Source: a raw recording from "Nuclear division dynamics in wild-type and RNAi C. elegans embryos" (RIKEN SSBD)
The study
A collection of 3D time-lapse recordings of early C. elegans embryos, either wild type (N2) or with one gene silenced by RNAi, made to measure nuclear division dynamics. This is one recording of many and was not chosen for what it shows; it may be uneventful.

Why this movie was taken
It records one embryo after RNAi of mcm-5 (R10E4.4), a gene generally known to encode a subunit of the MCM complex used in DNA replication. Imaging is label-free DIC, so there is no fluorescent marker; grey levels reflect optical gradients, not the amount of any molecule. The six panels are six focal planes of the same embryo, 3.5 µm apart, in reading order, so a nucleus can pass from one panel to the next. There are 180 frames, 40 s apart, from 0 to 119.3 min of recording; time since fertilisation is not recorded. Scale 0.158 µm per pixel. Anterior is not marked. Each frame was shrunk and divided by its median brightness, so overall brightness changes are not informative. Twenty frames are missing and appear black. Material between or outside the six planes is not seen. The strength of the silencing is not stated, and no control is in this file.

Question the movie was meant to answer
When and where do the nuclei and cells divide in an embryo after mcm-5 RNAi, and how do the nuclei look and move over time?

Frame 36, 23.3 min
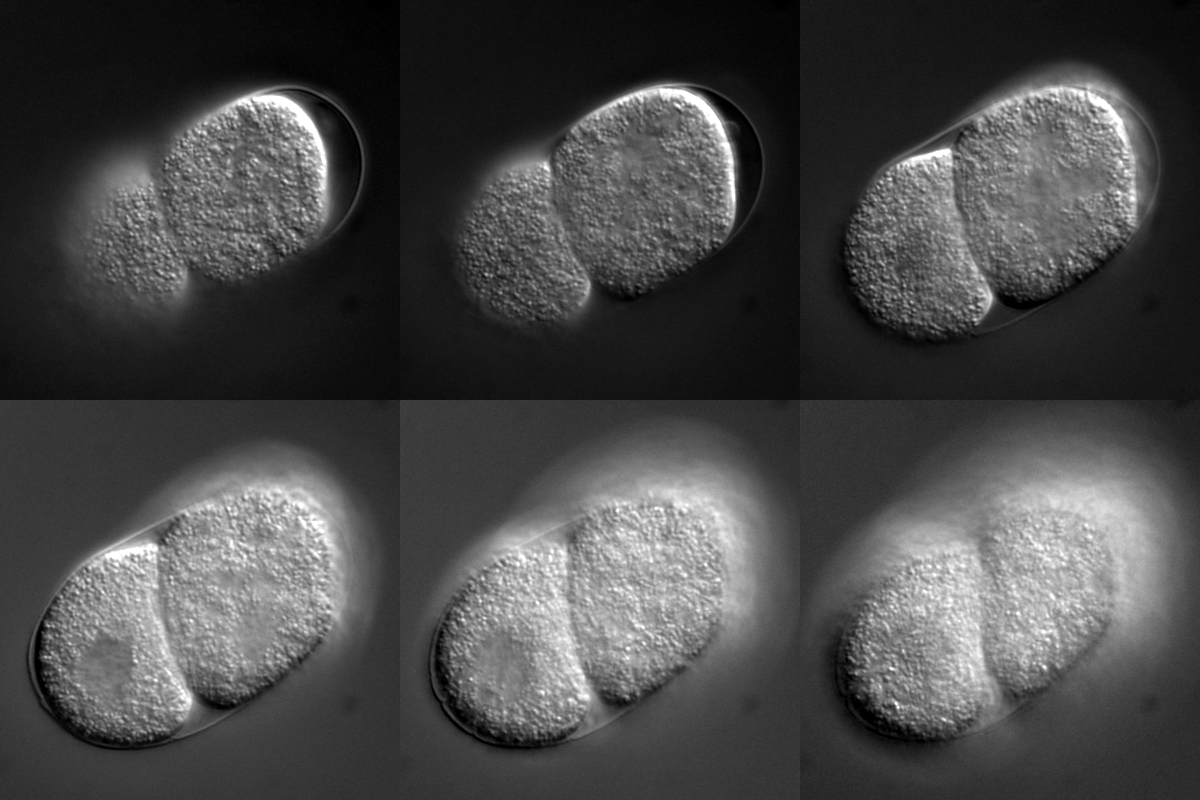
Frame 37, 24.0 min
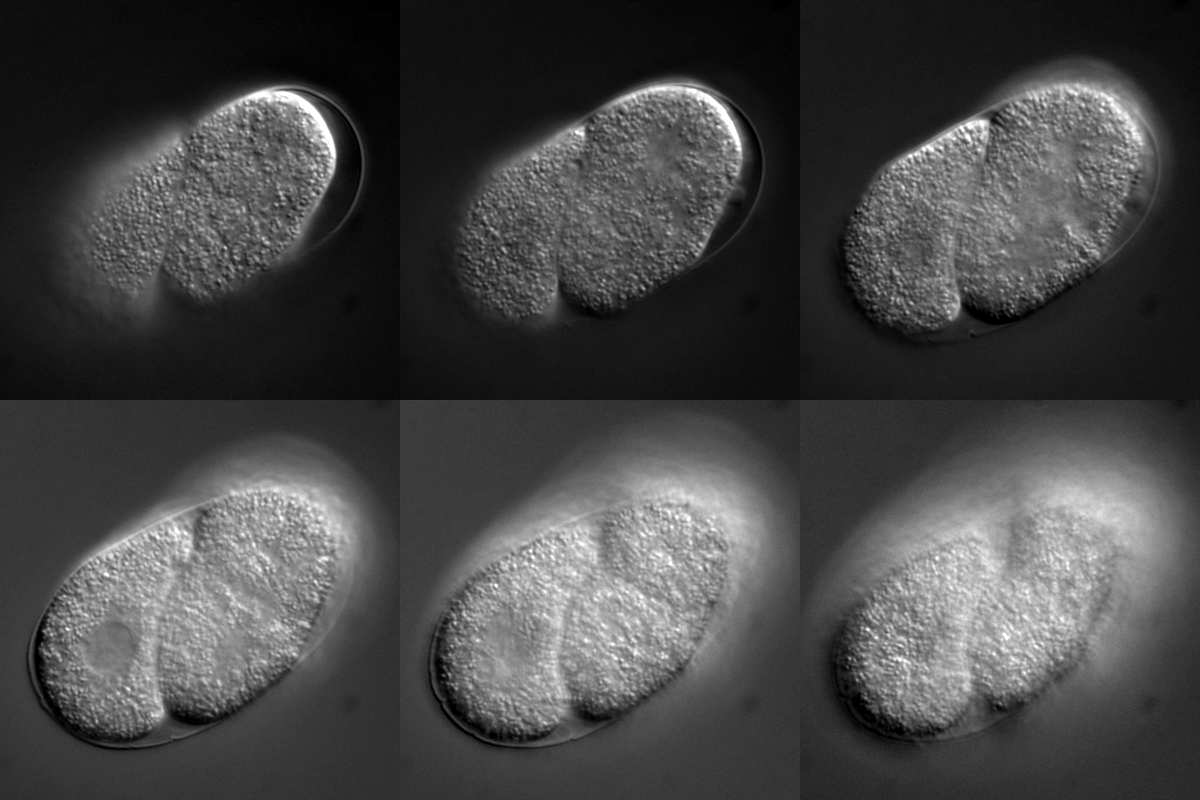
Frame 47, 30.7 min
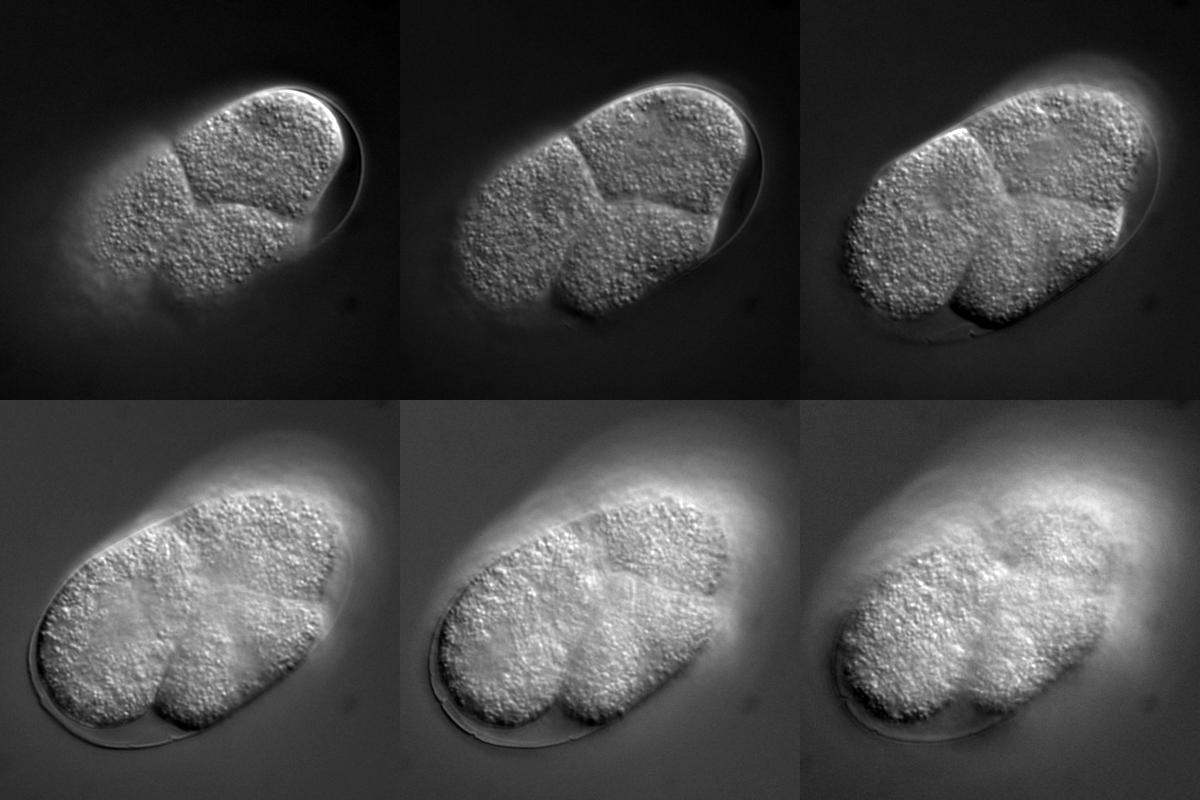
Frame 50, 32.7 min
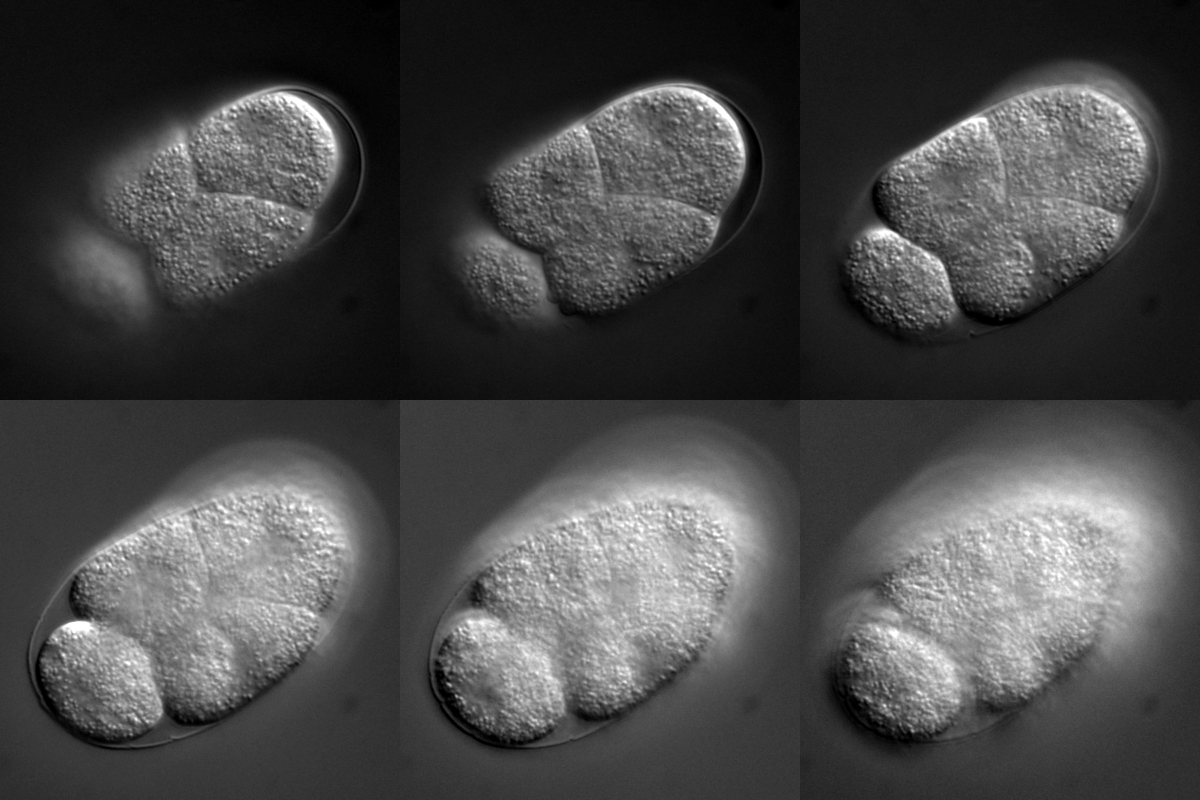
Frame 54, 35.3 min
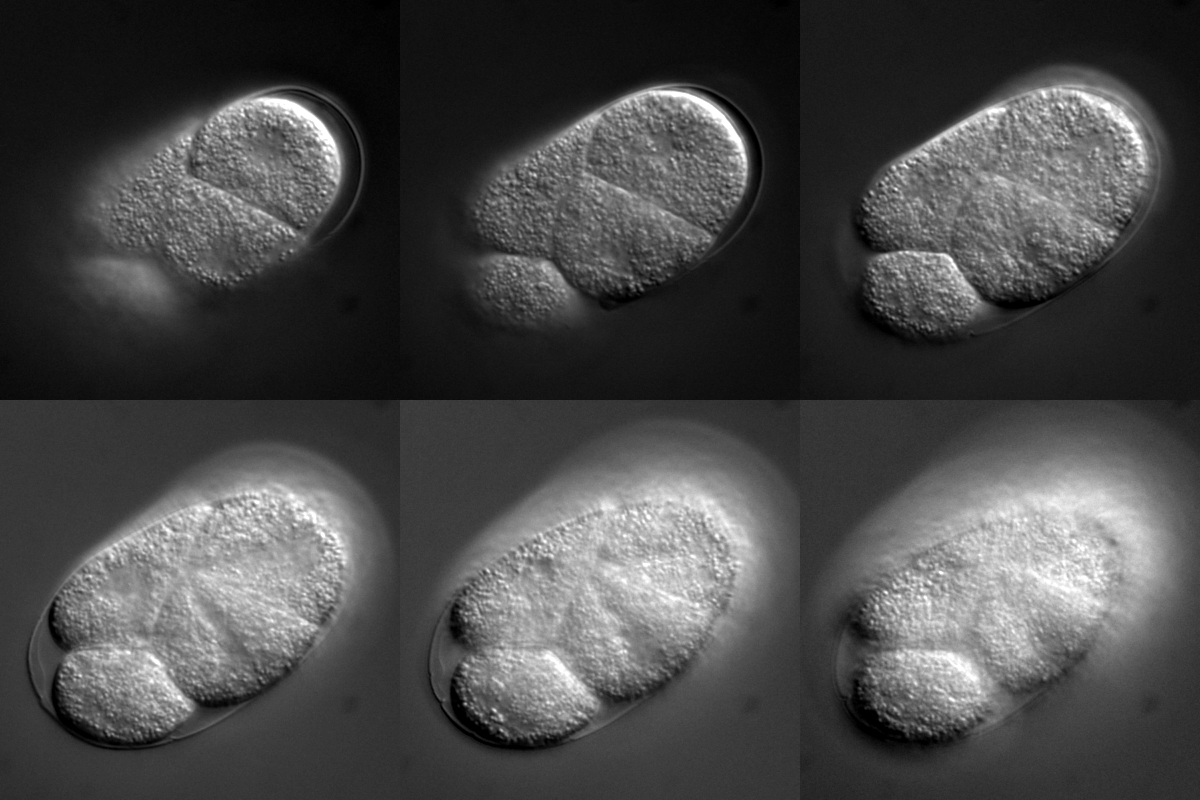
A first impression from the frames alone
P1's long delay falls before envelope breakdown, and the rest of mitosis is then brisk. Frames: AB is in anaphase with an early furrow at 24.0 min. P1's nucleus stays distinct to about 27.3 min, blurs by 28.7 min, and the cell is deeply furrowed at 32.0 min. The 7-8 min lag therefore lies mainly in interphase or mitotic entry. The notes give 2-3 min in two wild-type recordings and about 8 min in a second mcm-5 embryo. Inference: a checkpoint hold on mitotic entry, which would require partial rather than complete loss of origin licensing.

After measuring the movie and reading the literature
P1 divides late after mcm-5 RNAi
In two of two worm embryos with a DNA-copying helicase gene silenced, the rear cell of the two-cell stage divided about 7 minutes after its sister instead of about 2, and in the one embryo where it could be judged most of the extra wait came before its nucleus broke down, which resembles published effects of DNA replication faults.

What cannot be tested comes first. These movies contain no checkpoint loss, DNA marker, S-phase marker, dose series or control-RNAi embryo. The first reader's cause, a checkpoint hold that needs partial licensing, therefore stays untested.

What is seen is a late P1. Normally AB divides about two minutes before P1. Here AB furrows at frame 37 and P1 at about frame 48, a 7.3 min lag. The lag is long in 2 of 2 mcm-5 embryos and in 0 of 4 wild-type embryos, which give 1.7-2.7 min. Measured from the first cleavage, the P1/AB ratio is 1.50 and 1.49 against 1.14-1.19, so a uniformly slow clock does not explain it, although AB is also 0.4-0.7 min beyond the wild-type range.

Where the delay falls is clear in only 1 of 2. In this embryo the P1 nucleus is a disc through frame 42 and gone by frame 44. About 4 of 5 extra minutes precede envelope breakdown. The following 3.0 min to furrowing exceeds all four wild-type values (1.2-2.7), so mitosis is near normal rather than brisk. This rests on the eye: the texture measure rises at frames 43-44 but then falls back into its interphase range. In the second mcm-5 embryo the nuclear area blurs as AB divides, about 8 min before P1 furrows, and a longer mitosis is not excluded. The planes are separate, not projected, but a nucleus between planes could mimic fading; furrow times are not affected.

A replication-linked delay is the best explanation, because P1 responds more strongly than AB to replication stress and cdc-7 or GINS loss delays P1. Two facts weigh against the partial-licensing version. Intermediate mcm-7 depletion delays the first cell cycle, whereas full depletion gives bridges with little delay. Here no first-cycle delay is evident, though only one wild type was compared and this movie starts late. Also, just after first cleavage the two nuclear areas are irregular and face each other across the membrane. That looks like bridged chromatin, but has no DNA label; damage carried over from the first mitosis may contribute.

The nearest opened paper is PMC5068962, with the same readout for other replication genes. The predicted biphasic dose response is already published for mcm-7 in P0 (PMC4521082). What is left is mcm-5 as another gene of a known class, in two embryos, and it may be in papers I could not open. The record says nothing of it. Interest is low.

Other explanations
(1) Carry-over from the first mitosis (bridged or cut chromatin slows or damages the P1 nucleus). For: bridge-like shapes at f19-24, no clear P0 delay. Against: by eye P1 has a round nucleus by f37-42 (size not measured). About 0.3, and it may itself act through the checkpoint. In a check the authors report an AB/P1 difference even when stress (UV-C) first occurs at the two-cell stage.
(2) Prolonged P1 mitosis. Main: only about 1 min extra after NEBD, about 0.1 as main cause. Second embryo: not excluded (blur f44-45, furrow f56.5), about 0.4.
(3) Temperature or general sickness. Against: P1/AB ratio 1.5 in 2 of 2, 1.14-1.19 in 4 of 4 wild type. For a small part: AB intervals are 0.4-0.7 min above the wild-type maximum. Under 0.05 for the lag.
(4) Changed polarity or daughter size. Not measured; about 0.05-0.1.
(5) Imaging. There is no projection or averaging: the planes are separate and each frame is divided by its median, which cannot move furrow times. A nucleus lying between planes 3.5 µm apart or tilting could mimic fading, so NEBD is less secure than furrowing; main was checked in planes 3-5. f46 is black just before the P1 furrow in main, f44 before the AB furrow in the second embryo: shifts of 1-2 frames, too small for an 11-frame lag.

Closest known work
Nearest opened: PMC5068962, cdc-7 mutants raise the P1/AB interphase ratio, timed by DIC from P0 furrow to NEBD; it cites Benkemoun 2014 for P1 delay after depletion of all four GINS subunits. Same cell, readout and direction; different gene.
PMC4521082 (opened): graded mcm-7 RNAi in the first cell cycle. Full dose: bridges, little or no delay; 50-25%: bridges and maximal delay; 17-8%: no checkpoint delay, occasional bridges. Same complex, NEBD readout and the biphasic dose response the first reader predicted; differs in subunit, cell (P0) and markers.
PMC5058509 (opened): HU and UV-C; P1 delay index larger than AB; cites div-1, sld-2 and ATL-1/CHK-1 work. Same cell and DIC timing; different stress.
PMC7615117 (opened): mcm-7 RNAi delays chromosome decondensation; no P1 timing in passages seen.
PMC4033775 and PMC3265957 are not in the open collection. Brauchle 2003, Encalada 2000 and Korzelius 2011 seen only as citations.
Left as new: only mcm-5 as the gene (n = 2 embryos), and it may be in papers I could not open.

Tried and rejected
Texture as an automatic NEBD clock: shows a step in four wild-type movies, though 070111_02 needed a corrected seed (redone); weak in main and ambiguous in the second mcm-5 embryo, so not relied on there. The same measure for the AB nucleus failed its positive control: it missed the visible wild-type AB nucleus, so it was not used. Temperature was rejected by the P1/AB ratio. Eight searches gave no passage on mcm-5 P1 timing. Nuclear and cell sizes, and P0 timing in three wild types, were not measured.

